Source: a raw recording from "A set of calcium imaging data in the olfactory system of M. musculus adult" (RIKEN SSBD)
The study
Two-photon GCaMP imaging in living adult mice, at several levels of the olfactory system (sensory neuron cell bodies, their axon terminals in glomeruli, mitral/tufted cells). The collection compares activity during nasal airflow and during odors at several dilutions.

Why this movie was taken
It is one of repeated trials at several airflow rates; this is rate 100 (probably mL/min), field anterior1, trial 1. It shows olfactory sensory neuron axon terminals in olfactory bulb glomeruli; the GCaMP variant is not recorded. Both panels show the same 509 x 509 µm field (1.99 µm per pixel). Left: fluorescence in gray, fixed contrast, lightly smoothed. Right: dF/F against the mean of 0-9 s: black no change, red +12%, yellow +32%, white +60% or more, blue -10%, cyan -20%. 104 frames, 0.429 s apart, 0.0 to 44.2 s of a 45 s recording. Stimulus times are not recorded; an onset near 13 s is only inferred from sampled trials of the series, and the end is unknown. Frames are a 3-frame running mean, with no motion or bleaching correction and detector offset not subtracted. Single sniffs cannot be resolved; fast flicker or banding may be aliasing. The recording was not chosen for its content and may be uneventful.

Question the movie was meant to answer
Does fluorescence in the sensory axon terminals change during nasal airflow at this rate, and if so where and when?

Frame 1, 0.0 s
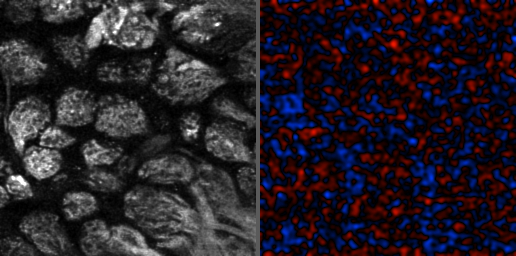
The axons of olfactory sensory neurons end here in glomeruli, the compact neuropil islands where they synapse onto mitral, tufted and periglomerular cells. GCaMP in the axons outlines about two dozen glomeruli, separated by dark gaps where unlabelled periglomerular cells and glia probably sit. Fibre bundles sweep between and into the glomeruli, most clearly beside the large striated one, as expected where the olfactory nerve layer feeds its targets.

From other work, each glomerulus collects axons from neurons expressing one odorant receptor. Spikes open presynaptic calcium channels, and the calcium that drives glutamate release also brightens GCaMP. Many sensory neurons also respond to pressure, so airflow alone may excite them; the trial asks which glomeruli respond at this rate. Brightness differences between glomeruli mix indicator level, axon density and resting calcium, so they do not rank activity.

The terminals now appear to be at rest. The dF/F map is mostly fine-grained, mixed-sign noise, with no glomerulus strongly raised. One elongated glomerulus has a slightly low upper part, and a small neighbour is slightly high. These could be spontaneous or breathing-linked fluctuations, but a single frame cannot separate them from noise or slight movement.

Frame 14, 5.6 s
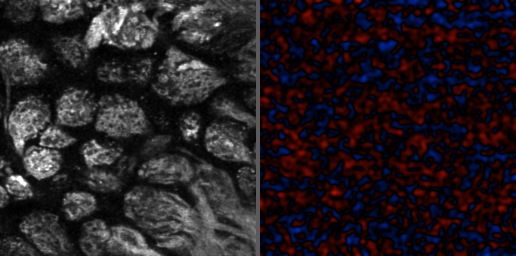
The sensory axon terminals stay near resting calcium, with no sustained response in any glomerulus. The two differences noted at 0.0 s have gone by 0.9 s. At 2.6 s they briefly and weakly reverse, with the elongated glomerulus slightly high and its small neighbour slightly low, so neither was the start of a lasting response. They could reflect spontaneous or breathing-linked firing, but noise or slight tissue movement explains them as well.

Around 4.7 s the signal leans weakly positive in broad bands, including a faint patch over the large triangular glomerulus that has faded by 5.6 s. The bands cross glomeruli and the dark gaps alike, which argues against receptor-specific input and fits aliased breathing or pulse movement, or slow brightness drift. The glomeruli keep their shape and position, so this stretch serves as a quiet reference for later airflow, although activity too brief or too weak for this sampling would be missed.

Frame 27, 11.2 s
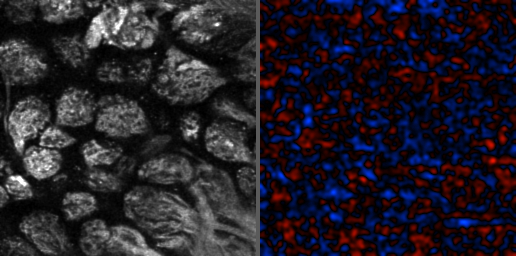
The sensory axon terminals remain near resting calcium, and no glomerulus brightens or dims as a unit through 11.2 s. The frames after 9 s are the stronger test, because they no longer contribute to the reference mean. They still scatter around zero, so terminal calcium has not shifted lastingly and bleaching is probably slight on this timescale.

The weak bias keeps changing sign: slightly negative across much of the field at 7.3 s, then about +1% in the upper half and near zero below at 9.4 s. By 11.2 s thin horizontal streaks of both signs cross the lower glomeruli and the fibre bundles beside the large striated one. Receptor-specific input should instead fill a glomerulus and stop at its border. The tissue has moved sideways by less than 0.1 µm, so straight bands that ignore anatomy better fit brief brightness fluctuations or depth movement during line scanning than sideways displacement, though weak breathing-linked firing could be hidden beneath. If airflow starts near 13 s, as inferred, this is still pre-stimulus rest.

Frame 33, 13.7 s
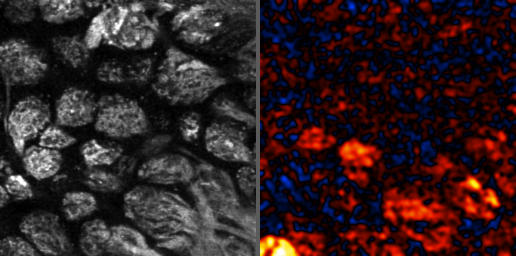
The axon terminals of several glomeruli now take up calcium, the first receptor-specific pattern in this trial. The glomerulus cut off by the lower-left corner leads clearly at 13.3 s, averaging about +14%, while the large striated one and the fibre-rich area beside it rise faintly. By 13.7 s the corner glomerulus averages about +32%. The fibre-rich area and two small central-left glomeruli average roughly +7-15%, the striated one about +7%, and the right-hand glomerulus +4%; local strands are brighter. A small oval glomerulus beneath the striated one rises with them.

These rises largely fill individual glomeruli and spare neighbours, including bright ones, while the tissue stays in place to within about 0.1 µm, so synchronous sensory-neuron firing fits better than movement. The same glomeruli fire at the same time in repeat trials at this rate, so the response is locked to the stimulus, presumably airflow onset. Pressure-sensitive neurons probably drive it, though odorant traces in the air could too; in other work airflow alone excites sensory axons in about half of glomeruli (PMC13116878).

The rise starts earlier the lower a glomerulus lies in the image. If lines are scanned from top to bottom, that order would follow from the air starting partway through a frame, so the corner's lead may owe more to sampling time and a stronger response than to earlier input. The quiet upper glomeruli may be insensitive, slower or simply not yet sampled.

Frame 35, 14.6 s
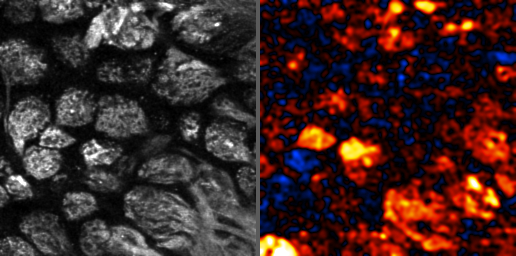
More sensory-neuron inputs join the response as calcium in the early-responding terminals reaches its peak. The corner glomerulus averages about +40%, with its brightest part beyond the display limit. The two small central-left glomeruli climb to about +26% and +36% in their centres, and the striated glomerulus, fibre-rich area and right-hand glomerulus average roughly +11-17%. The small oval one beneath the striated glomerulus reaches about +15%.

The upper glomeruli prove responsive: spots at the top edge reach about +30%, and part of the large bright top cluster about +8%. The cluster reaches half its peak about 0.4 s after the striated glomerulus, which one top-to-bottom scan of the frame could explain by itself. The top-edge spots lag it by about 0.6 s, so only a few tenths of a second at most may be biological delay, from weaker drive, slower recruitment or later-arriving odorant traces. The triangular glomerulus remains near baseline, so input is still selective.

The round glomerulus just below one small responder dims to about -5%. Repeat trials show the same dip at the same time, so it is a stimulus-locked response. Reduced tonic firing could lower its calcium, as could presynaptic inhibition by GABA and dopamine from interneurons (known from other work, PMC7304284, PMC7335155).

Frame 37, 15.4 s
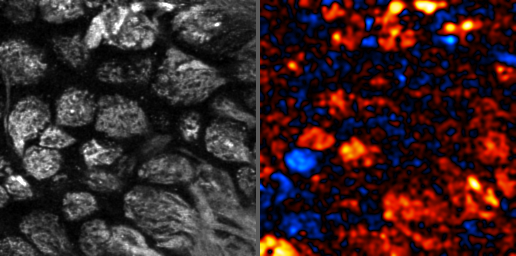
Calcium in the early-responding terminals is already falling, while input to some upper glomeruli still builds. From 14.6 to 15.4 s the centres of the two small central-left glomeruli drop from about +26% and +36% to +13% and +21%; the corner falls from about +40% to +25%, and the striated and right-hand glomeruli also weaken. Clearance is outpacing calcium entry there, probably because the sensory neurons adapt, as reported in the periphery during sustained odor (PMC4585128), or because presynaptic inhibition grows. At rate 300 the same terminals hold their calcium for about 10 s after this onset, which makes an early end to the airflow unlikely. The top-edge spots meanwhile rise from about +30% to +41%, and the upper cluster holds near +8%, so receptor types adapt at different speeds.

The round glomerulus deepens to about -12%, filling its outline while its small neighbour stays positive, which fits suppressed firing or calcium entry. The lower-left glomerulus reverses from a weak rise of about +3% to a weak dip. The rim of the left-edge glomerulus is about 9% low, and focal losses appear inside the upper cluster and the upper-right glomerulus. The measured sideways movement, about 0.1 µm, would change these by only about 1%, and the same places respond in repeat trials, so local inhibition or reduced firing is the better explanation.

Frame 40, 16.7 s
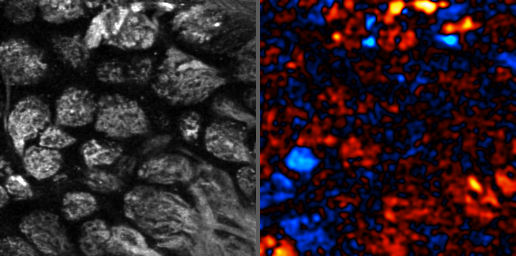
Calcium clearance now dominates in the early-responding terminals while suppression spreads elsewhere. From 15.4 to 16.7 s, the right-hand glomerulus returns nearly to baseline, both small central-left glomeruli fall to about +6%, and the corner drops to about +12%. This steady decline favours sensory-neuron adaptation or presynaptic inhibition over a brief breathing-linked dip. The airflow has probably not ended, because the top-edge spots are still near +38% and the right-edge and fibre-area signals persist.

The round glomerulus deepens to about -14%, and the lower-left one drops to about -5% across its interior. The left-edge loss begins to spread inward from its rim. Because suppression outlasts its neighbours' excitation, it may reflect slow inhibition or silenced tonic firing. The small oval glomerulus beneath the striated one falls from its early rise to slightly below baseline, so one input can pass from excitation towards suppression.

The focal losses inside the upper cluster and the upper-right glomerulus deepen to about -12% and -19% beside spots that stay high. They keep building without any matching step in tissue position, so adjacent inputs probably respond in opposite directions here, although a small depth shift cannot be excluded.

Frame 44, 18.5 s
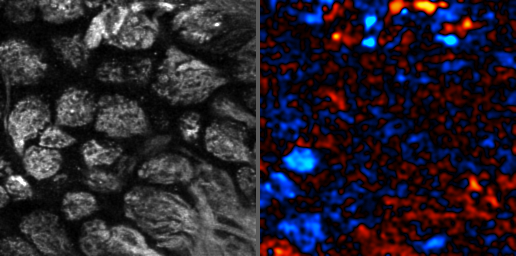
The excited sensory axon terminals keep only a low level of calcium, while the suppressed ones stay low. From 16.7 to 18.5 s the second small central-left glomerulus reaches baseline, the right-edge glomerulus falls to about +6%, and the striated glomerulus and fibre area keep only +2-5%. The corner drops to about +6% and then stops falling, so a weak maintained input probably follows the adapted burst. The top-edge spots also decline, from about +38% to +23%, but remain the strongest responders.

The round glomerulus deepens slightly to about -16%, and the lower-left one to about -7%. With neighbouring excitation nearly gone, ongoing loss of tonic firing or slow inhibition would fit. The small oval glomerulus beneath the striated one is now about 12% low, having been 15% high at 14.6 s. Repeat trials show this reversal too, so it is probably a genuine switch from excitation to suppression or to post-burst silence. The left-edge loss surrounds a near-baseline centre.

The upper cluster's broad rise fades while its focal losses deepen to about -18%. Falling positive spots beside deepening negative ones do not behave like the two sides of one fixed displacement; separate excited and suppressed inputs fit better.

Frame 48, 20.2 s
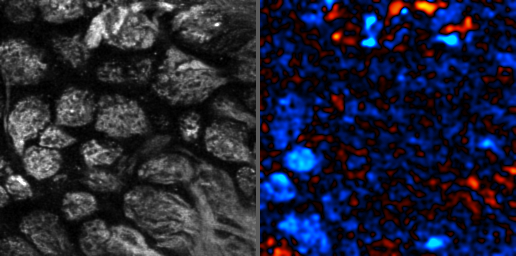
Suppression is now the main glomerulus-wide response, while a few inputs keep a low maintained excitation. From 18.5 to 20.2 s the striated glomerulus reaches baseline and the fibre area keeps only patches; the corner glomerulus stays about 4% up and the top-edge spots about 17% up.

The left-edge glomerulus drops further, to about -11%, with its rim near -19%. The measured sideways movement would change that rim by only 1-2%, so reduced terminal calcium explains most of it. The round glomerulus holds near -15%, the lower-left one deepens to about -11%, and the small oval one beneath the striated glomerulus to about -17%. Part of the right-hand glomerulus, excited earlier, is now about 14% low. These dips and their staggered onsets recur in repeat trials, which suggests separate inputs losing tonic firing or gaining presynaptic inhibition.

By 20.2 s the whole field, dark gaps included, leans slightly negative, by about 2% in the glomeruli. Drift may therefore account for part of the elongated glomerulus's new weak dip and for the 3-5% loss in the small glomerulus to the upper right of the lower-left one. The focal losses in the upper cluster persist at about -17%.

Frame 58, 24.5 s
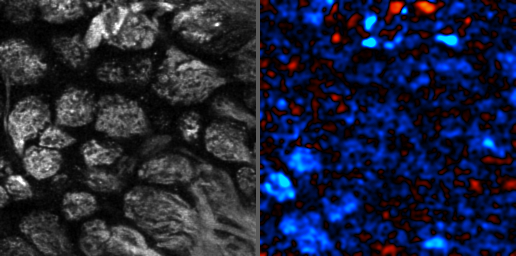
The remaining maintained excitation switches off together, while the suppressed terminals stay low. The corner glomerulus, steady at about +5% from 20.2 to 23.2 s, falls to -2% by 24.5 s. The fibre area drops to baseline, the upper-right spot falls from about +17% to +3%, and the top-edge spots begin to decline. Terminals in different glomeruli falling within about 1 s suggest a shared loss of drive, probably the end of airflow. In a rate-300 trial, strongly and continuously excited terminals collapse at this same time, which supports a stimulus lasting about 10 s. The earlier decline was therefore adaptation or presynaptic inhibition rather than the end of flow.

The round glomerulus eases only slightly, from about -15% to -13%, and the lower-left one stays near -10%. The left-edge and small oval glomeruli remain about 13% and 17% low. The small glomerulus to the upper right of the lower-left one reaches about -7%, but the field itself is about 3% low, so its own loss is slight and unproven. The small responder above the round glomerulus rises weakly around 21.0-22.3 s, then fades, which does not exceed ordinary fluctuation by much.

The focal losses in the upper cluster outlast the drop in the positive spots, so excitation and suppression there end separately.

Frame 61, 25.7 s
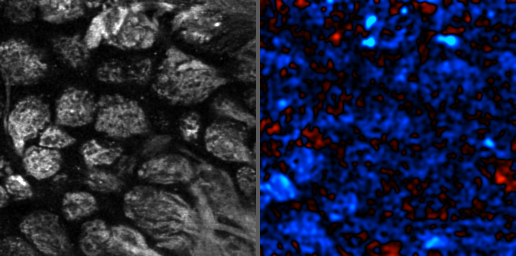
With the probable loss of airflow drive, excited terminals finish clearing their calcium and suppression starts to ease. From 24.5 to 25.7 s the top-edge spots fall from about +13% to +2%, so their long rise was slowly adapting input rather than a fixed tissue shift. The round glomerulus rises from about -13% to -8%. The lower-left one and the rim of the left-edge one recover by a few percent, while the left-edge mean changes little, from about -13% to -11%. Tonic firing may be returning or presynaptic inhibition waning as excitation stops. The rest of the field stays about 3% low, so a general brightening does not explain the round glomerulus's recovery.

The small glomerulus to the upper right of the lower-left one barely changes, at about -6%. Two early responders are weakly positive: the small glomerulus above the round one, by about 3%, and the small right-edge glomerulus, which still averages about +4%, with a brighter patch. The right-edge signal never fully cleared and may be a slow tail rather than returning input.

The focal losses in the upper cluster and upper-right glomerulus stay near -18%, close to the display limit, so suppression at those sites is slower to lift.

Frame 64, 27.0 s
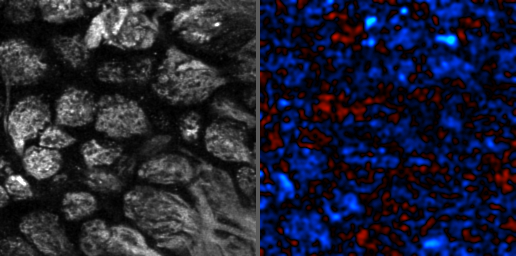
Suppression keeps easing in the sensory axon terminals, though not equally across inputs. From 25.7 to 27.0 s the round glomerulus recovers from about -8% to -5%, the lower-left one from about -8% to -5%, and the left-edge one from about -11% to -6%. Returning tonic firing or waning presynaptic inhibition after the probable end of airflow would fit. The field as a whole also drifts back by 1-2%, so some of this recovery is not receptor-specific. The small glomerulus to the upper right of the lower-left one stays near -4%, little different from the general drift.

The left-edge glomerulus recovers mainly in its interior, leaving a rim about 12% low where its loss began; slow sideways drift can supply only a few percent of that. The small oval glomerulus beneath the striated one remains about 11% low.

The small responder above the round glomerulus stays weakly raised and the right-edge glomerulus is slightly lower than before, so renewed input is unproven. A weak positive band crosses two central glomeruli and the gap between them, which fits brightness fluctuation better than receptor-specific input. One focal loss in the upper cluster begins to lift while that in the upper-right glomerulus persists, so they probably reflect separate inputs.

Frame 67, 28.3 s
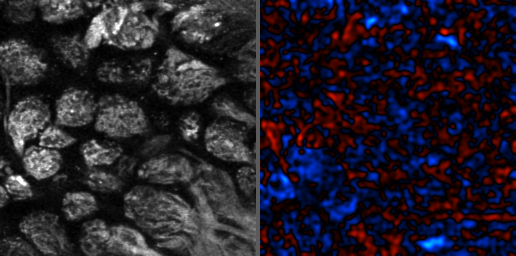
Most sensory axon terminals are back near resting calcium, and the slowest suppressed inputs now begin to recover. From 27.0 to 28.3 s the focal losses in the upper cluster and the upper-right glomerulus ease from about -13% and -18% to -8% and -11%. The suppressed part of the right-hand glomerulus returns to baseline. Their recovery, several seconds after excitation ended, suggests slowly returning tonic firing or fading presynaptic inhibition. Much of the field also moves by 1-2% from slightly negative to mixed or slightly positive, so the triangular glomerulus's loss of its weak dip probably reflects general drift rather than new input.

Against that rise, the round glomerulus holds near -5%, so its recovery has paused. The left-edge glomerulus stays about 4% low around a near-baseline centre, and the small oval one beneath the striated glomerulus stays about 12% low. Uniform brightness drift cannot explain this, so residual suppression remains plausible. The lower-left glomerulus becomes shallower, but partly with the field.

The small responder above the round glomerulus is only patchily positive, which does not support renewed input. A thin streak crossing the fibre area fits scan noise better than axonal activity.

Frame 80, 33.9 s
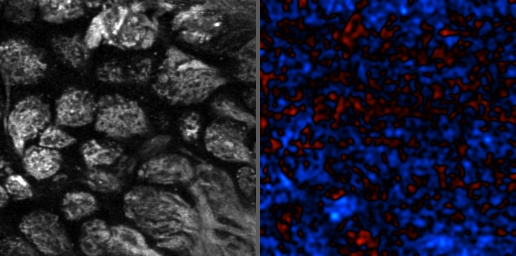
Most sensory axon terminals stay near resting calcium as the remaining suppression fades. The focal losses in the upper cluster and upper-right glomerulus shrink from about -8% and -11% at 28.3 s to within a few percent of the field by 31-32 s, so suppression there outlasts the probable end of airflow by several seconds before it lifts. The round glomerulus is nearly level with the field by 33.9 s, and the oval one beneath the striated glomerulus recovers patchily.

The small glomerulus to the upper right of the lower-left one is only patchily low at 30.0-30.9 s, then averages about -7% by 33.9 s, with one spot near -20%. The field also leans about 2% negative by then. Repeat trials show no consistent loss here, so a local focus or brightness fluctuation is as likely as renewed suppression. The left-edge loss is a thin rim streak at 30.0-30.9 s, beside an opposite-sign streak along a neighbour's margin; slow sideways drift could supply a few percent of it.

The small right-edge glomerulus reaches about +8% around 30-31 s, then returns close to baseline by 33.9 s. In repeat trials it stays weakly raised in this period, so this is probably fluctuation on a slowly decaying response rather than separate bursts of input. Two central glomeruli are raised only at 32.2 s, too briefly to count as a response.

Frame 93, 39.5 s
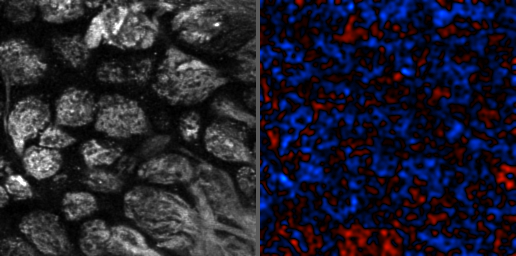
Most sensory axon terminals stay near resting calcium, with no clear glomerulus-wide response left. The small glomerulus to the upper right of the lower-left one is about 5% low at 34.8 s, becomes patchy from 35.6 to 37.8 s, and averages only about -2% by 39.5 s, the same as many neighbours. Its fluctuations fit local focus or brightness change at least as well as returning tonic firing. The round glomerulus has rejoined the field's own slight negative bias.

The small right-edge glomerulus is weakly up at 34.8-35.6 s, weakens, then averages about +5% at 39.5 s, with a brighter patch. It also stays a few percent up in repeat trials, so a slow tail of the earlier response with fluctuation on it is more likely than distinct new bursts. Breathing-linked or spontaneous input remains possible.

A thin positive streak along the upper margins of two central glomeruli has gone by 36.9 s, and the left-edge rim loss stays narrow; slow drift of the tissue may contribute a few percent to the rim. The bottom glomeruli brighten patchily at 36.9 and 39.5 s but not between, and the later patch has a straight upper edge, so renewed receptor input is unsupported.

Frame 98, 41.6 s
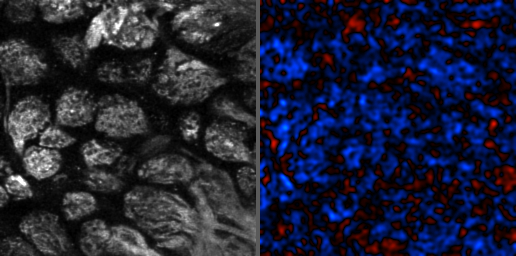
Most sensory axon terminals stay near resting calcium, and no glomerulus gains a clear new response. By 41.6 s much of the field leans negative, by about 2%, with dark gaps falling alongside glomeruli, so brightness drift or depth movement explains this better than a general loss of input. The large upper glomerulus at the left edge averages about -5% by then, slightly beyond its surroundings. Reduced tonic firing is possible there, but the excess is small and recent.

The small glomerulus to the upper right of the lower-left one is low along its lower part at 39.9-40.3 s, averaging about -4%, then weakens to spots.

The small right-edge glomerulus stays about 4-6% up at 39.5-40.3 s, then weakens. At 40.8-41.2 s a loose positive band also crosses the striated glomerulus and fibre area, so the signal is less specific then. The bottom glomeruli's patchy rise mostly fades by 41.6 s, leaving renewed receptor input unsupported.

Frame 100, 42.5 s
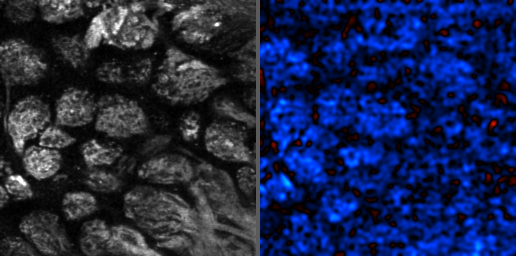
Fluorescence in the sensory axon terminals falls almost everywhere within 0.9 s, most likely a shared brightness change rather than a receptor-specific response. From 41.6 to 42.5 s the glomeruli go from about -2% to -5% on average, with the triangular one, two central ones and the left-edge glomeruli mostly near -5 to -8%. Their outlines emerge because the dark gaps fall by only about 1%. That difference comes largely from the detector offset: with a darker black level, dim and bright tissue fall by nearly the same proportion. The tissue does not move sideways, and its fine texture stays as sharp as before. A drop in excitation light or detection would fit well, and a very small depth shift remains possible. A shared loss of tonic firing is less likely, because that should spare the gaps.

The upper left-edge glomerulus no longer stands out, weakening the case for reduced firing there. The small glomerulus to the upper right of the lower-left one is low across most of its outline again, but only slightly beyond others. The left-edge rim streak persists. The small right-edge glomerulus loses its rise as the field falls, so intermittent input gains no support.

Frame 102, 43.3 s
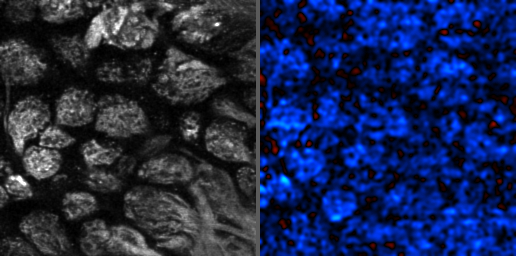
The sensory axon terminals stay about 5% below their reference fluorescence from 42.5 to 43.3 s, with no new excitation. The shared fall has levelled off rather than rebounding, so it outlasts a single frame, although the running mean makes these frames overlap. Dark gaps are still involved and the two central glomeruli become patchier, which continues to favour a small brightness or depth change over a field-wide loss of firing.

The small glomerulus to the upper right of the lower-left one averages about -8%, only about 3% beyond the other glomeruli, and its deepest loss lies along its lower margin. Reduced tonic firing or presynaptic inhibition is therefore possible but weakly supported. The round glomerulus is also about 8% low, slightly beyond its surroundings, so a trace of its earlier suppression may remain. The small right-edge glomerulus shows no renewed rise.

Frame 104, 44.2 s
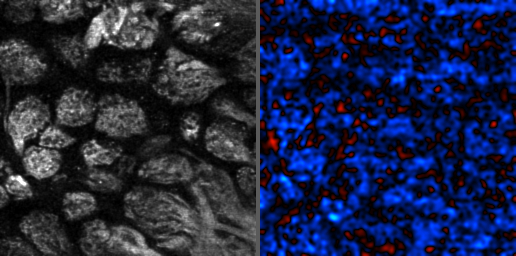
The sensory axon terminals end the recording near resting calcium, as the shared fall eases slightly between 43.3 and 44.2 s. Dark gaps and glomeruli return toward zero together and no glomerulus brightens as a unit, so this fits a reversible brightness or focus change better than renewed input.

The small glomerulus to the upper right of the lower-left one loses most of its excess dip, leaving mainly a spot near -20% on its lower margin, which favours a local imaging change there over suppression of the whole glomerulus. A small positive patch grows beside the left-edge glomerulus's tapered end, in a gap or along its rim, so it is unlikely to be terminal calcium.

Across the trial, terminals in selected glomeruli rose from about 13.3 s, adapted within a few seconds, and kept a low maintained excitation that switched off near 24 s, consistent with about 10 s of airflow. Other glomeruli were suppressed from about 14.6 s and recovered only after that. Both patterns recur in repeat trials and the tissue moved sideways by only about 0.3 µm overall, so they are probably real responses. These data cannot separate pressure from odorant traces.

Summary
Olfactory sensory neurons send axons to glomeruli, each collecting, from other work, neurons expressing one odorant receptor. Spikes admit calcium into the terminals, which drives glutamate release and brightens GCaMP. From 0 to about 13 s the terminals stayed near resting calcium. At 13.3-13.7 s calcium rose in the lower-left corner glomerulus, the large striated one, the fibre area and two small central-left glomeruli; parts of the upper cluster, top-edge spots and a small right-edge glomerulus followed by 14.6 s. Mean rises peaked near +40% in the corner and top-edge spots and +10-30% in most others. Most then fell within 2-3 s, although the corner kept about +5% and the top-edge spots +17-20% until a shared drop at 23.2-25.7 s, probably the end of airflow. The first decline therefore reflects adaptation or presynaptic inhibition rather than the end of flow. The round glomerulus dimmed from 14.6 s to about -15%, and left-edge, lower-left and focal upper sites also dipped; a small oval glomerulus beneath the striated one switched from +15% to about -17%. Most suppression lifted between 25 and 32 s. Later changes were weak, and a field-wide brightness fall came at 42.5 s.

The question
Mostly answered. Fluorescence changes selectively: it rises from 13.3 s in the corner, striated, two small central-left and right-hand glomeruli, then in upper and right-edge ones, and falls in the round, left-edge, lower-left and some upper sites. The strongest frames are 13.7-15.4 s for excitation and 18.5-24.5 s for suppression. Changes fill individual glomeruli while neighbours such as the triangular one stay near baseline. The same pattern recurs in three repeat trials at this rate, and at rate 300 excitation is sustained until about 24 s. Sideways movement of about 0.3 µm over the whole trial is far too small to cause it. Without recorded stimulus times or a no-flow control, airflow as the cause is very likely, not proven. Pressure cannot be separated from odorant traces, and a stimulus-locked depth shift cannot be fully excluded.

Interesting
1. The round glomerulus loses calcium while its small neighbour gains it, keeps the loss until about 25 s, and starts recovering once the maintained excitation stops. Lateral presynaptic inhibition or silenced tonic firing could do this; GABA-B and D2 receptors on these terminals are known from other work (PMC7304284, PMC7335155). Confidence is high that the dip is real, because it recurs in every trial checked, and low on mechanism. Test with local GABA-B and D2 receptor blockers and by imaging the cell bodies in the epithelium.

2. The response has an early burst and a weak maintained phase. The corner's burst differs little across rates 50, 100 and 300, but its maintained phase is absent at 50, weak at 100 and strong at 300. Early drive may therefore signal onset, and sustained drive flow rate. Confidence is moderate, as only one trial each at 50 and 300 was compared and the brightest pixels are clipped. Test with several trials per rate and odor-filtered air. Most of the apparent 0.4-0.8 s delay of upper glomeruli could come from scan order, so faster imaging is needed before reading it as biology.

3. The small oval glomerulus beneath the striated one is first excited, then suppressed for more than 10 s, in all trials at this rate. Post-burst silence of the sensory neurons or delayed inhibition could explain it. Confidence is high for the sequence, low on mechanism. The small right-edge glomerulus instead keeps a slow, fluctuating tail after its first response; its later rises of 4-8% are not convincing separate bursts. Test both with respiration recording and long no-airflow controls.

